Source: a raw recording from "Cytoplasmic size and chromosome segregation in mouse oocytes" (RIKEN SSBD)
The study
The authors halve or double the cytoplasm of mouse oocytes, film controls alongside, and test whether cytoplasmic size affects the acentrosomal spindle, the chromosomes and entry into anaphase in meiosis.

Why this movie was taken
It is one of a collection of raw recordings made to compare oocytes of different cytoplasmic size. Whether this oocyte is halved, doubled or a control was not recorded. Left panel: confocal fluorescence, a maximum projection of 11 planes 4 µm apart, so depth is lost. The archive names no markers: green (EGFP channel) is probably spindle microtubules and magenta (mCherry channel) probably chromosomes, both inferred. Right panel: transmitted light, middle plane only. 0.119 µm per pixel; field 53 µm. 200 frames, about 4.87 min apart, 0 to 968.8 min; the stage at the first frame is not recorded. Whole-field jumps are probably the microscope re-centring. Images are smoothed, with gamma 0.8 and one fixed contrast per channel, so weak signal may be mostly background; bleaching is uncorrected. 18 frames are missing and black. The recording was not selected for its content and may be uneventful.

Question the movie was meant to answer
How do the shape and arrangement of the green and magenta signals change over time in this oocyte, and does it divide, and if so when and how?

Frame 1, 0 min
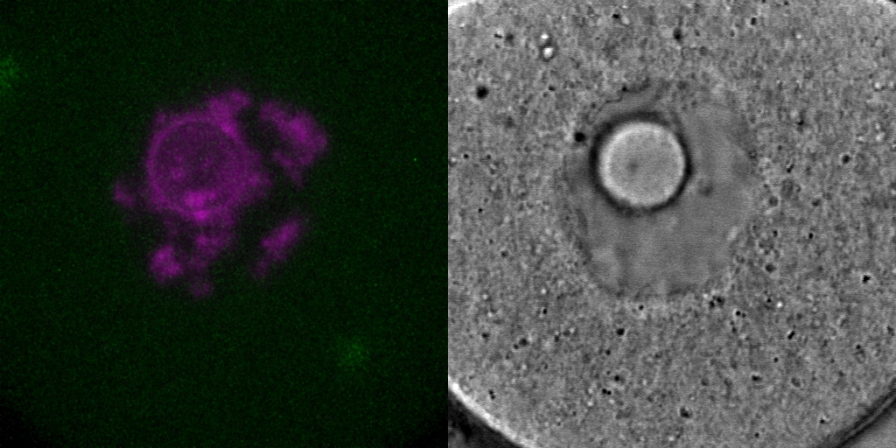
This is a mouse oocyte still arrested in prophase of meiosis I, before entry into division. Its large nucleus, the germinal vesicle, is about 21 µm wide in transmitted light, smooth against the granular cytoplasm, and holds one compact nucleolus. The probable chromosome marker rings the nucleolus and extends into separate clumps through the nucleoplasm. In other work, chromatin around the nucleolus marks well-grown oocytes that have largely silenced transcription and can usually resume meiosis.

The probable microtubule marker is diffuse and weak, with no spindle. Two faint patches far from the nucleus may be cytoplasmic microtubule-organizing centres (MTOCs).

Known physiology predicts the next steps: when cAMP falls, CDK1–cyclin B activates, the nuclear envelope breaks down and the bivalents condense. Lacking centrioles, the oocyte builds its spindle from many MTOCs and chromosome-driven microtubule assembly, then moves it to the cortex and expels a small polar body. Anaphase waits until the spindle checkpoint allows APC/C to act. A larger cytoplasm may dilute the nuclear and chromosome-derived factors behind spindle focusing and that checkpoint, which is what the experiment probes.

The visible arcs of the cell edge suggest a diameter near 70 µm, close to normal, but that does not settle which treatment group this oocyte belongs to.

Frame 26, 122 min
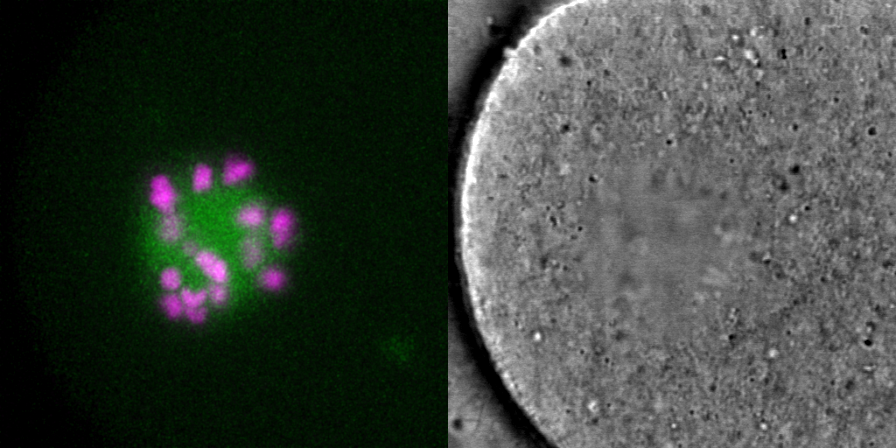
The oocyte has resumed meiosis and is now in prometaphase I, with a microtubule ball and no poles yet. At 29 min the nuclear envelope boundary is blurring and the nucleolus shrinking; by 34 min both are gone and the chromatin is drawing into a brighter, more compact mass. This places germinal vesicle breakdown at about 29–34 min and fits CDK1 activation.

The probable microtubule marker rises among the chromosomes by 49–54 min and forms a rounded mass by 83 min. This local assembly probably reflects chromatin-generated RanGTP together with nearby MTOCs, which are not resolved here. Meanwhile the tangled chromatin separates into compact bodies, probably bivalents. By 102–122 min many lie around the ball's rim; those apparently inside may sit on its near or far face. In other mouse oocytes, microtubules push bivalents outward like this before the spindle elongates.

The ball keeps large granules out, leaving a smooth cytoplasmic zone. Of the faint cytoplasmic patches, one stays about 16 µm from the ball, perhaps an unrecruited MTOC. Another comes from about 12 to 6 µm away between 83 and 117 min while the ball hardly grows, so it may be an MTOC being drawn in, although oocyte rotation seen in projection could contribute.

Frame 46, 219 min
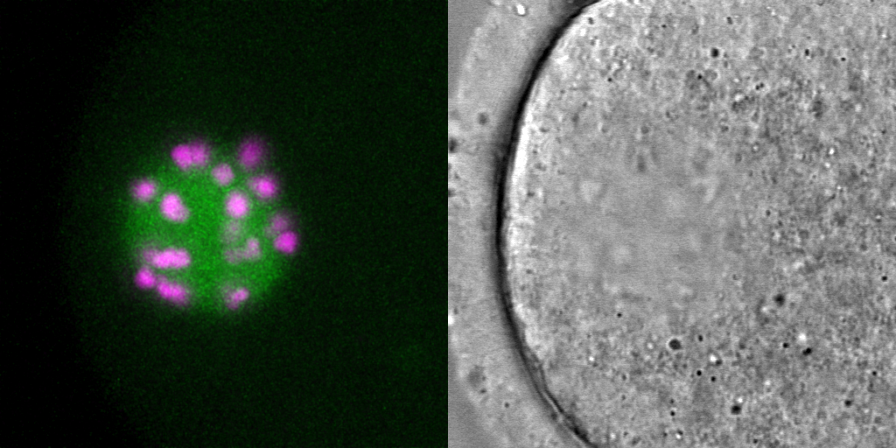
The oocyte stays in prometaphase I, building up an apolar microtubule ball rather than elongating a spindle. The ball grows from roughly 17 to 20 µm across but stays round, with no focused poles. Continued chromatin-driven assembly, probably with MTOC material now mixed in, would explain growth without an axis.

The bivalents keep changing neighbours yet stay scattered over the ball, neither gathered into a belt nor aligned on a plate. In other mouse oocytes, kinesin-5 and MTOC sorting turn the ball bipolar some hours after envelope breakdown, and stable kinetochore attachments come later still. About three hours have passed here, so this is not yet clearly a delay.

The ball's near edge also moves from about 15 to 8 µm from the closest cortex, more than its growth alone explains, although a turn of the oocyte could contribute. If real, this drift precedes a bipolar spindle, and actin-driven cytoplasmic forces may cause it. The nearer cytoplasmic patch lies about 4–6 µm from the ball until 200 min and cannot be told from it after 204 min, so an MTOC may have joined the ball. The distant patch stays about 15–17 µm away and is still faintly visible at 219 min.

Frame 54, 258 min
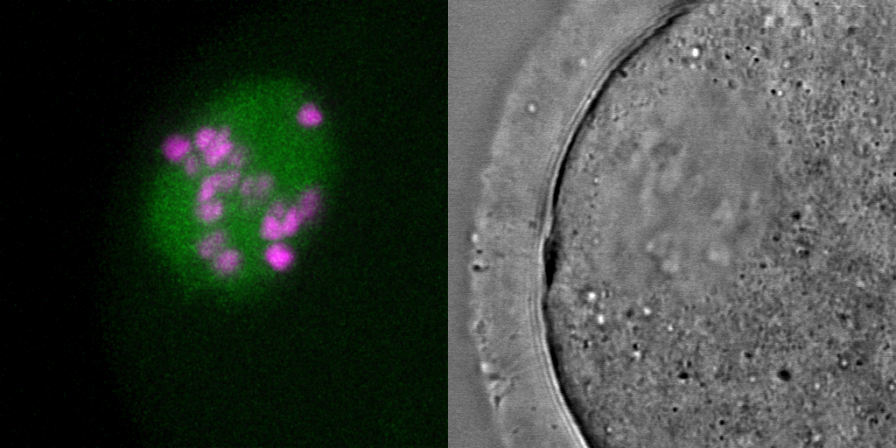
The oocyte is breaking the symmetry of its microtubule ball and building an early bipolar spindle, though it is still in prometaphase I. The ball begins to lengthen by 234 min and reaches about 27 by 20 µm by 258 min. Its ends stay broad, with no bright focused poles. The axis tilts differently between time points, so the spindle or the whole oocyte is turning.

The bivalents reorganize along with it. Through 243 min they remain widely spread, but by 253–258 min most form a loose belt across the axis, leaving two chromosome-poor microtubule caps. One bivalent remains near an end, so this is not yet a metaphase plate. In other mouse oocytes, kinesin-5 slides antiparallel microtubules apart and MTOCs sort to the ends while chromosome arms are pushed toward the equator; that probably explains this shift.

Bipolarization starting more than three hours after envelope breakdown is not clearly abnormal. The distant patch is still faintly visible at 253 min, so any MTOC there remains unrecruited.

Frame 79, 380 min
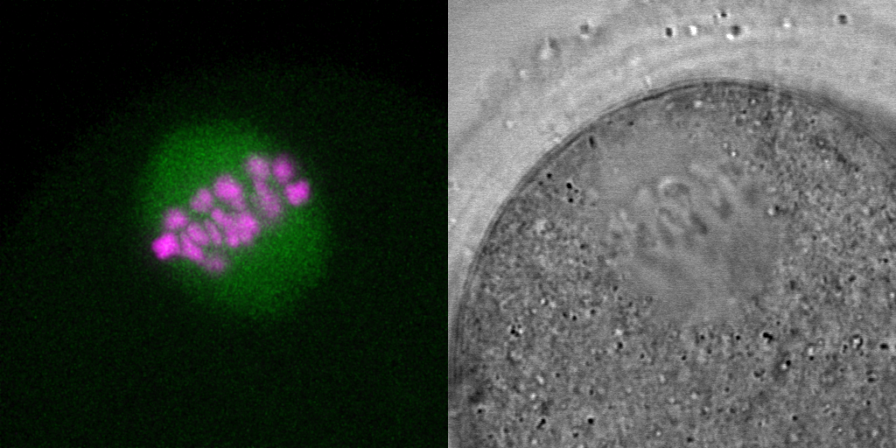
The oocyte has gathered its bivalents into a metaphase-I-like plate on a bipolar spindle, but has not entered anaphase. At 277–297 min the bivalents still look scattered, partly because the spindle is tilted in projection. By 321 min a side view shows a plate about 7 µm thick and 20 µm across, on a barrel roughly 25–27 by 18–20 µm.

Alignment is not yet finished. At 350–355 min, with the barrel in side view, one bivalent sits off the plate, about 6–7 µm toward one pole, so tilt cannot explain it; by 380 min no bivalent stands off on its own, so it probably rejoined. Whether it is the one that lay near an end at 258 min cannot be told. In other mouse oocytes such late outliers are common, as kinetochores release and correct faulty attachments. The wider belts at 341 and 360–370 min probably reflect spindle tilt instead. By 380 min many bivalents are drawn out along the spindle axis, some with a looped outline in transmitted light. This suggests homologous kinetochores pulled toward opposite poles while chiasmata hold them together; the paired-row look need not mean separation.

The spindle keeps its broad ends, so alignment improves without clear pole focusing. One end now faces the nearby cortex, a few micrometres away. About 5.8 hours after envelope breakdown, APC/C restraint has probably not yet lifted.

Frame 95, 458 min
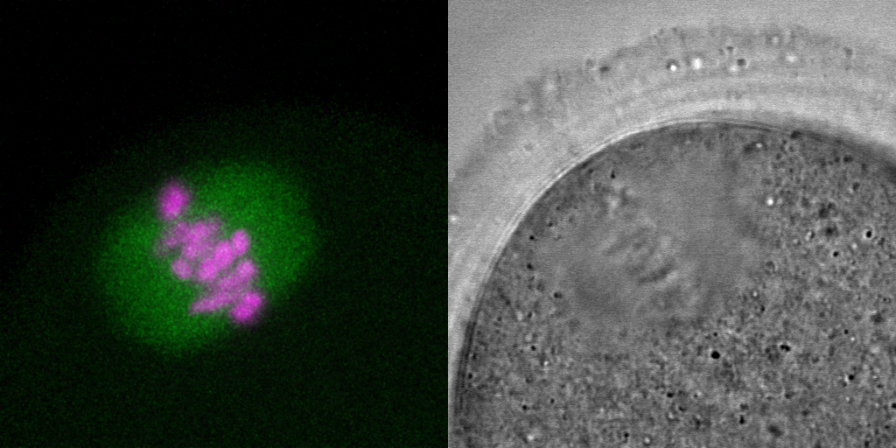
The oocyte remains in metaphase I, with no sign of anaphase, and its spindle swings around. The bivalents appear spread in an open ring with some inside at 404 min, probably because the spindle is seen partly end-on rather than because alignment was lost; by 458 min a side view again shows a compact belt about 7–8 µm thick. Many bivalents are drawn out along the axis, consistent with opposing kinetochore tension while cohesin still holds the chiasmata. One stands apart at the plate's rim, near the equator rather than a pole.

The spindle is still a broad-ended barrel about 24–26 µm long, no longer than before. It now lies roughly parallel to the nearby cortex, with the plate's edge facing it, whereas one end faced it at 380 min. Part of this change may be oocyte rotation seen in projection, but if real, spindle position is not yet fixed for polar body extrusion. In other work, actin moves and anchors it. About seven hours after envelope breakdown, waiting is not a delay: control mouse oocytes begin anaphase at 7–9 h (PMC6168559).

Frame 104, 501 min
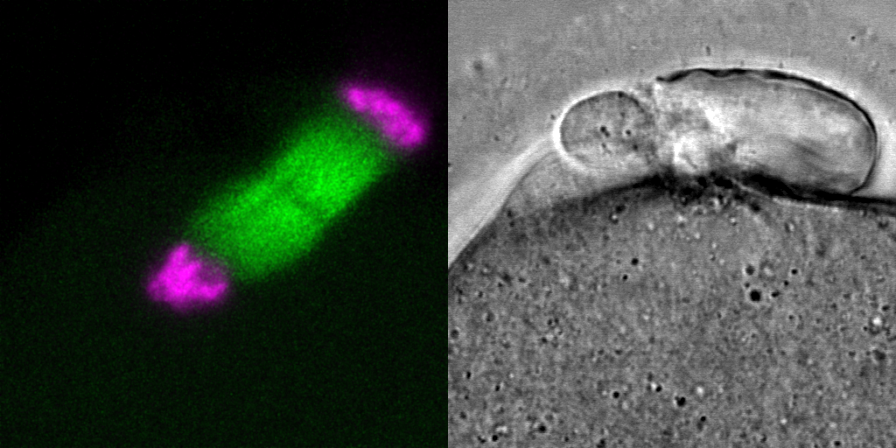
The oocyte has gone through anaphase I and is extruding its first polar body. At 472 min the bivalents, including the one standing apart earlier, lie in a tight plate. At 482 min the homologues are already two parallel sets about 20 µm apart, so anaphase began between 472 and 482 min, about 7.3–7.6 h after envelope breakdown, within the 7–9 h of control mouse oocytes (PMC6168559). The sets reach about 30 µm by 492 min and hardly separate further by 501 min. APC/C has probably degraded securin and cyclin B, letting separase cut arm cohesin. No laggard is resolved in projection.

The spindle enters anaphase lying nearly along the cortex. At 482 min the cortex bulges over both halves, with a cleft already cut between them beside the midzone. In other mouse oocytes, anaphase spindles not perpendicular to the cortex furrow early on the nearer side, because the midzone is close to it, and formin-driven actin then pushes one pole outward (PMC6168559). Here one bulge becomes a large protrusion holding one set, while only a small rounded bulge, perhaps a bleb, is left beside it.

The spindle narrows from roughly 17–20 to 12 µm and brightens between the sets as microtubules bundle into a midzone. Its dark equatorial line is probably antiparallel overlap that excludes the marker. Closure of the neck is not shown.

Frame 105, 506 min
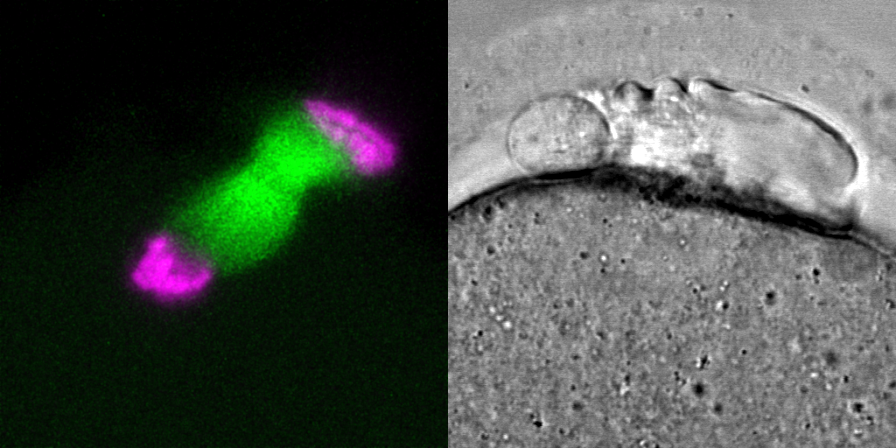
The oocyte is in late anaphase I to telophase I, and its cytokinetic furrow is now pinching the spindle. The midzone narrows from about 12 to 7–8 µm at the neck of the polar body, while the half-spindle inside the oocyte stays broad. RhoA-driven actomyosin is probably squeezing the microtubules into a tighter bundle, which would explain the brighter signal there and the fainter equatorial line. Microtubules still cross the neck, so abscission is not shown.

The chromosome sets appear closer, about 27 rather than 30 µm apart, nearly all from shortening of the polar-body half. Tilting or bending of that half is likelier than chromosomes moving back, since the outer set now overlaps microtubules in projection. Both sets stay compact.

New small bulges on the protrusion and slight swelling of the rounded bulge fit cortical contraction and blebbing. The oocyte's edge beneath them is sharper, but one optical plane cannot establish closure.

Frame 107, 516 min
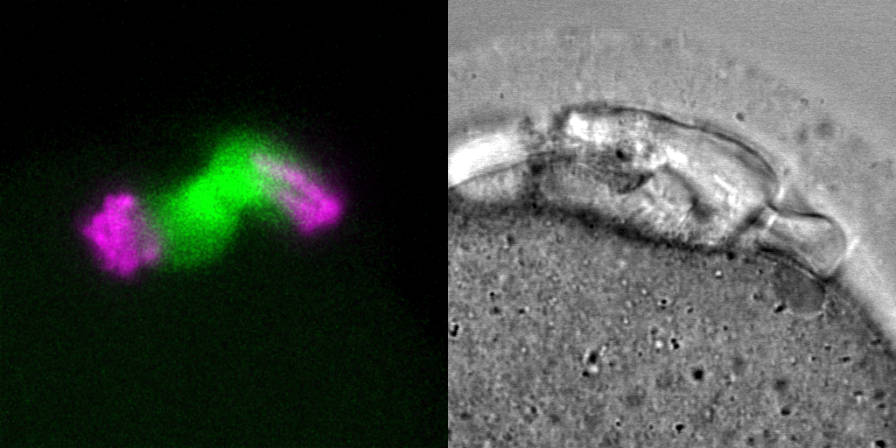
The oocyte is still in telophase I, and its spindle is bending at the neck as the polar body settles against the oocyte. The chromosome sets draw closer again in projection, from about 27 to 22 µm, while the polar-body half folds sharply away from the axis of the other half. This probably reflects bending and tilt, with some possible shortening of the half-spindles as CDK1 activity falls; chromosomes reversing their segregation is unlikely.

The retained set approaches the oocyte's edge, from about 12 to 3 µm, with 511 min in between. It may be swinging toward the cortex, but oocyte rolling could give the same view. Its broader, less dense outline fits a plate turning rather than clear decondensation.

Microtubules remain concentrated at the constriction and still link the two sides, so abscission is not shown. The protrusion's surface folds, and by 516 min a small lobe appears at its far end, suggesting ongoing actomyosin contraction and blebbing, although the optical section may also have shifted.

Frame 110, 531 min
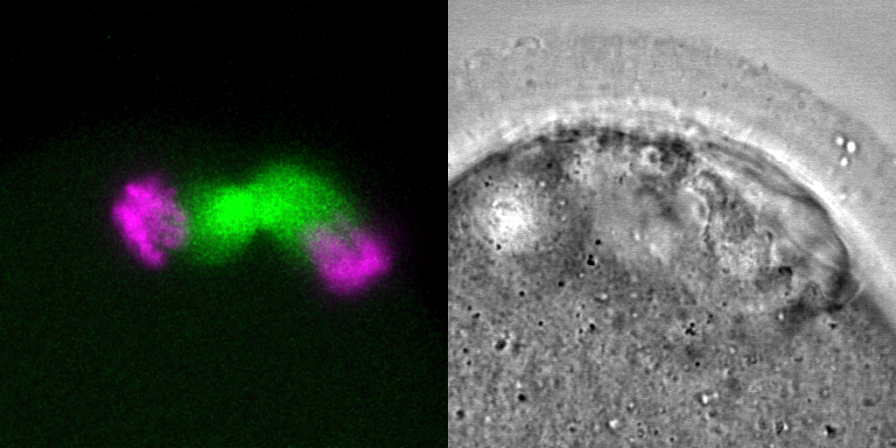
The oocyte is still in telophase I, with its polar body apparently turning over or under it and abscission still not shown. The clear border between protrusion and oocyte becomes patchy by 526 min and is hard to trace by 531 min. Oocyte rolling, which carries the border out of the single transmitted-light plane, is the likeliest reason. Retraction of the polar body would look similar, but the microtubule bridge still has a sharp notch, which argues that the furrow has not relaxed.

The microtubules now form two lobes joined at a waist about 6 µm wide, brightest beside the notch. Between 516 and 531 min the oocyte-side lobe shrinks and loses about a fifth of its signal, while the polar-body lobe holds steady. Microtubules are therefore probably disassembling first on the oocyte side as CDK1 activity falls, although tilt could contribute.

The chromosome sets no longer draw together: their spacing changes from about 22 to 24–25 µm. This supports the earlier view that the apparent approach was mostly bending and tilt, not reversed segregation. Both sets show a dense band with a fainter fringe facing the spindle, probably tilted plates; neither clearly decondenses.

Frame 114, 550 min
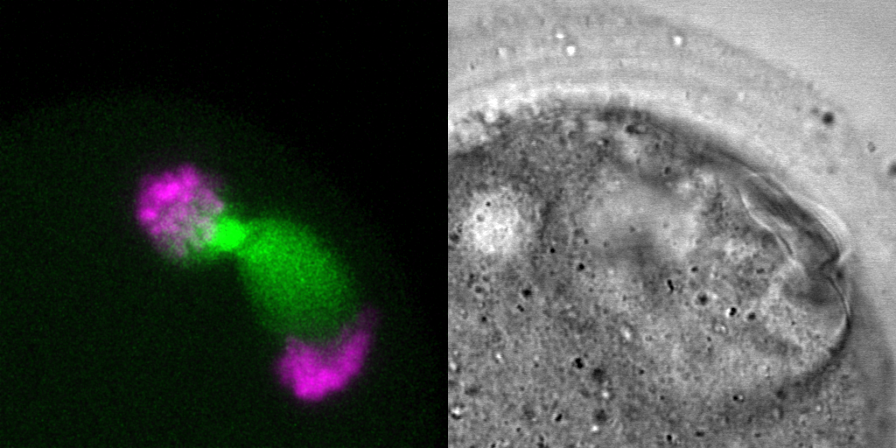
The oocyte is still in telophase I, and its furrow is tightening the spindle remnant toward a midbody-like bridge. The microtubule waist narrows from about 5–6 to 3–4 µm, most clearly by 550 min. A small, bright plug persists on its oocyte side, probably midzone microtubules squeezed together by the contractile ring. Signal still spans the neck, so abscission is not shown.

The two halves change length in opposite directions: the oocyte-side set moves from about 13 to 8 µm from the waist, the outer set from 12 to 18 µm, while the spacing between sets stays near 25 µm. This fits the bent spindle rolling, since the retained set now looks like a broad disc over its microtubules and the outer set like an edge-on crescent; real shortening of the oocyte-side half could contribute. Both remain condensed.

A curved boundary around the outer set becomes traceable again from 540 min, which further argues against polar body retraction.

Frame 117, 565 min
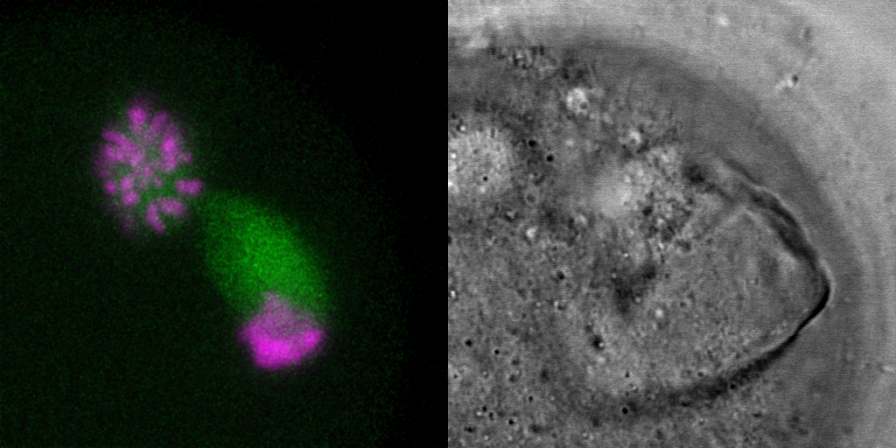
The oocyte is leaving telophase I: its half of the old spindle has come apart, while the polar-body half persists as a tapered mass. The bright plug at the waist is gone. On the oocyte side only a weaker oval mass of microtubules remains among the retained chromosomes, with a little over half the signal of 550 min, whereas the polar-body half loses only about a quarter. Low CDK1 activity after cyclin B loss probably destabilizes these microtubules. The two time points in between are missing, so this oval mass may be the old half-spindle's remnant or already new growth.

The retained chromosomes now separate into distinct rods and V shapes, probably dyads, in a rosette about 12 by 17 µm instead of 10 by 11 µm. Release from the spindle and a more face-on view could both contribute. They stay condensed, with no interphase nucleus, as expected between the meiotic divisions.

The outer set remains compact at the end of the tapered mass, inside a curved boundary that is now clear. No bright microtubule bridge is visible, which fits but does not prove abscission.

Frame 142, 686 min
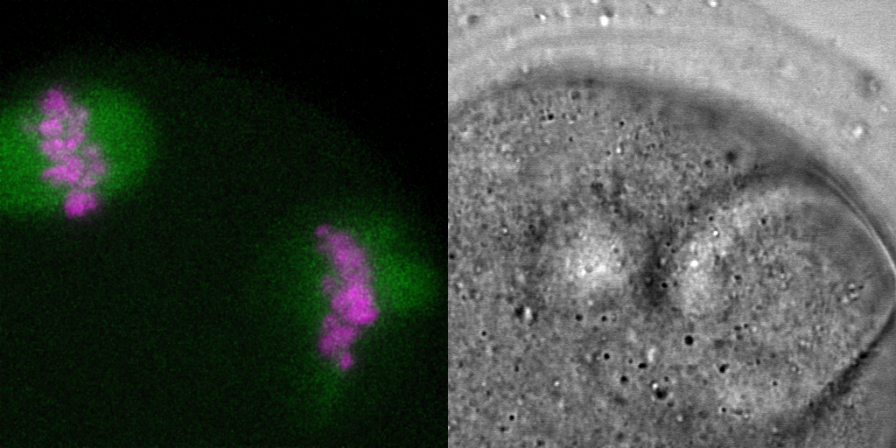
The oocyte has gone straight from meiosis I into meiosis II and now holds a metaphase-II-like spindle. Microtubules around the retained dyads are already increasing by 570 min and form a mass over 20 µm long by 575 min, within 10 minutes of their low point. Renewed CDK1 activity from cyclin B resynthesis, with Mos–MAPK, probably drives this; the chromosomes never decondense, so no interphase intervenes. Dyads appear scattered over a broad mass through 623 min, then form a band about 15 µm long across a barrel by 662–667 min. Alignment probably contributes, but a ring or plate turning from end-on to side view could too. At 686 min the spindle lies near the cortex and roughly parallel to it.

The polar body's microtubules rearrange rather than disappear. Their total signal changes little through 604 min as the taper broadens, and they then flank its still-condensed chromosomes, increasingly on the side away from the oocyte, perhaps a feeble second spindle. The two microtubule masses touch in projection until about 589 min, then part. The chromosome sets move from about 23 to 32 µm apart by 599 min and 35–36 µm by 686 min, and the polar body has a rounded border, strengthening the case for abscission. Arrest at metaphase II, normally maintained by Emi2, is expected but not yet shown.

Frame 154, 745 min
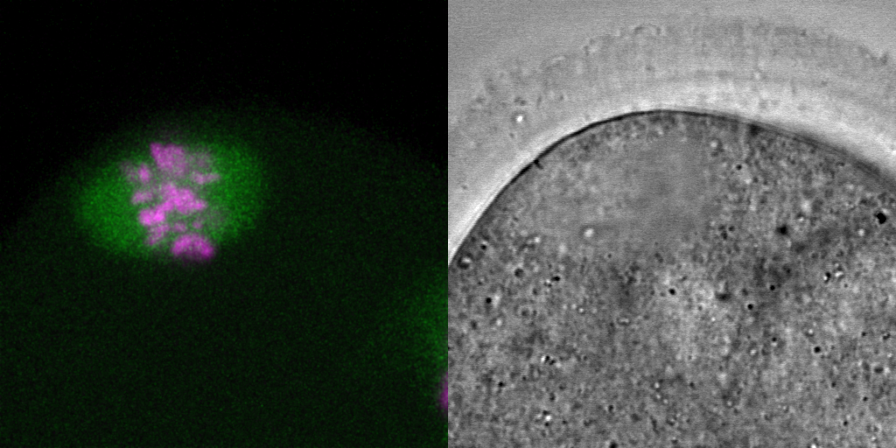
The oocyte holds its metaphase-II-like spindle without entering anaphase, which fits but does not yet prove arrest, presumably through Emi2 restraining APC/C. The barrel remains about 23–24 µm long with broad ends and lies roughly parallel to the cortex.

The dyads form a compact belt about 8–10 µm thick through 701 min, open by 716 min into a looser, ring-like array about 13–14 µm wide, narrow to about 10 µm at 730 min and widen again to 11–12 µm by 735–745 min. This back-and-forth is probably a plate tilting in projection, because a tilt near 30° would widen it this much while barely shortening the barrel. Real oscillation or looser alignment cannot be excluded. It also supports turning as part of the apparent alignment by 667 min. Dyads drawn out along the axis suggest that sister kinetochores are under opposing tension.

The polar body chromosomes stay condensed with faint microtubules through 735 min, then largely leave the field. Their distance from the oocyte's set grows to about 41 µm, probably through oocyte rolling. A granule-free zone now marks the spindle in transmitted light, as its plane comes into focus.

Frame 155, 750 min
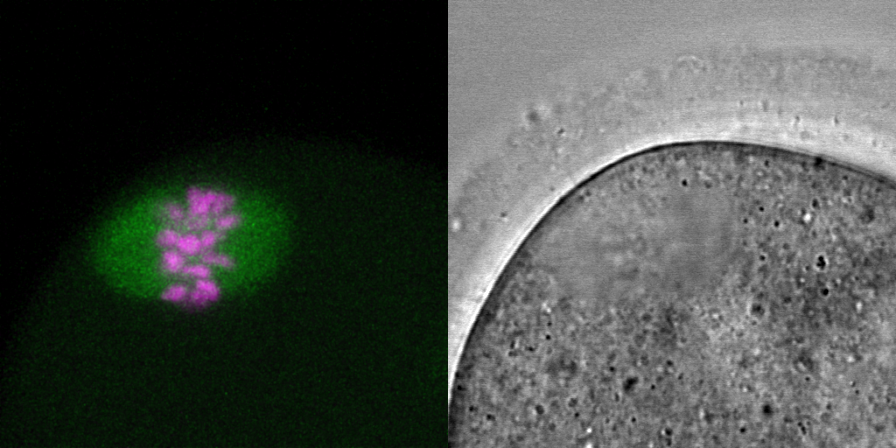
The oocyte stays in a metaphase-II-like state with no sign of anaphase. Its dyads tighten from a band about 12 µm wide to one of about 9–10 µm, still some 14 µm long, now lying more squarely across the spindle axis. The dyads that had been spread toward the two ends now lie closer to the equator, and no group separates toward a pole.

So quick a reversal of the looser array supports the earlier view that it was largely a tilted plate, now turning back toward side view. The spindle's slight apparent lengthening, from about 23 to 24–25 µm, fits that, though it is near measurement error. Dyads oscillating on their kinetochore microtubules could add to the change.

The barrel keeps its broad ends and its place beneath the cortex, in the same granule-free zone. The polar body chromosomes are now out of view, as expected from the field shift, so their state cannot be followed here.

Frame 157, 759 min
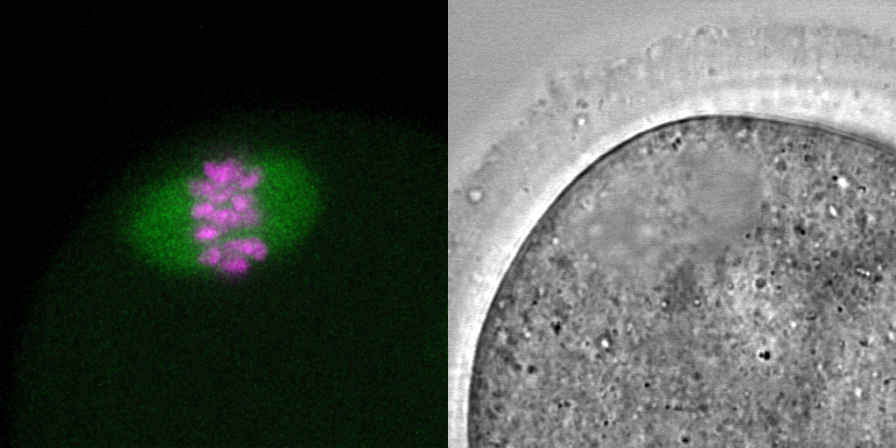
The oocyte keeps its metaphase-II-like spindle and shows no anaphase. The dyads stay in one equatorial belt, about 14 µm long and now 8–9 µm wide. The slight narrowing continues the earlier tightening but is near measurement error, and the barrel stays about 24–25 µm long with broad ends. With no group moving toward a pole and no midzone clearing, APC/C probably remains restrained.

The spindle swings by roughly 10–15° relative to the field, mostly by 755 min, and remains just beneath the cortex. Its belt turns with it, so the barrel and dyads probably move as one unit. Nearby granules also change arrangement, which fits slight oocyte rolling or a change of optical plane. Cytoplasmic flow could contribute: in other mouse oocytes, Arp2/3-dependent actin streaming helps hold the metaphase II spindle near the cortex. Granular texture now shows through part of the granule-free zone, again suggesting a shifted plane rather than organelles invading the spindle.

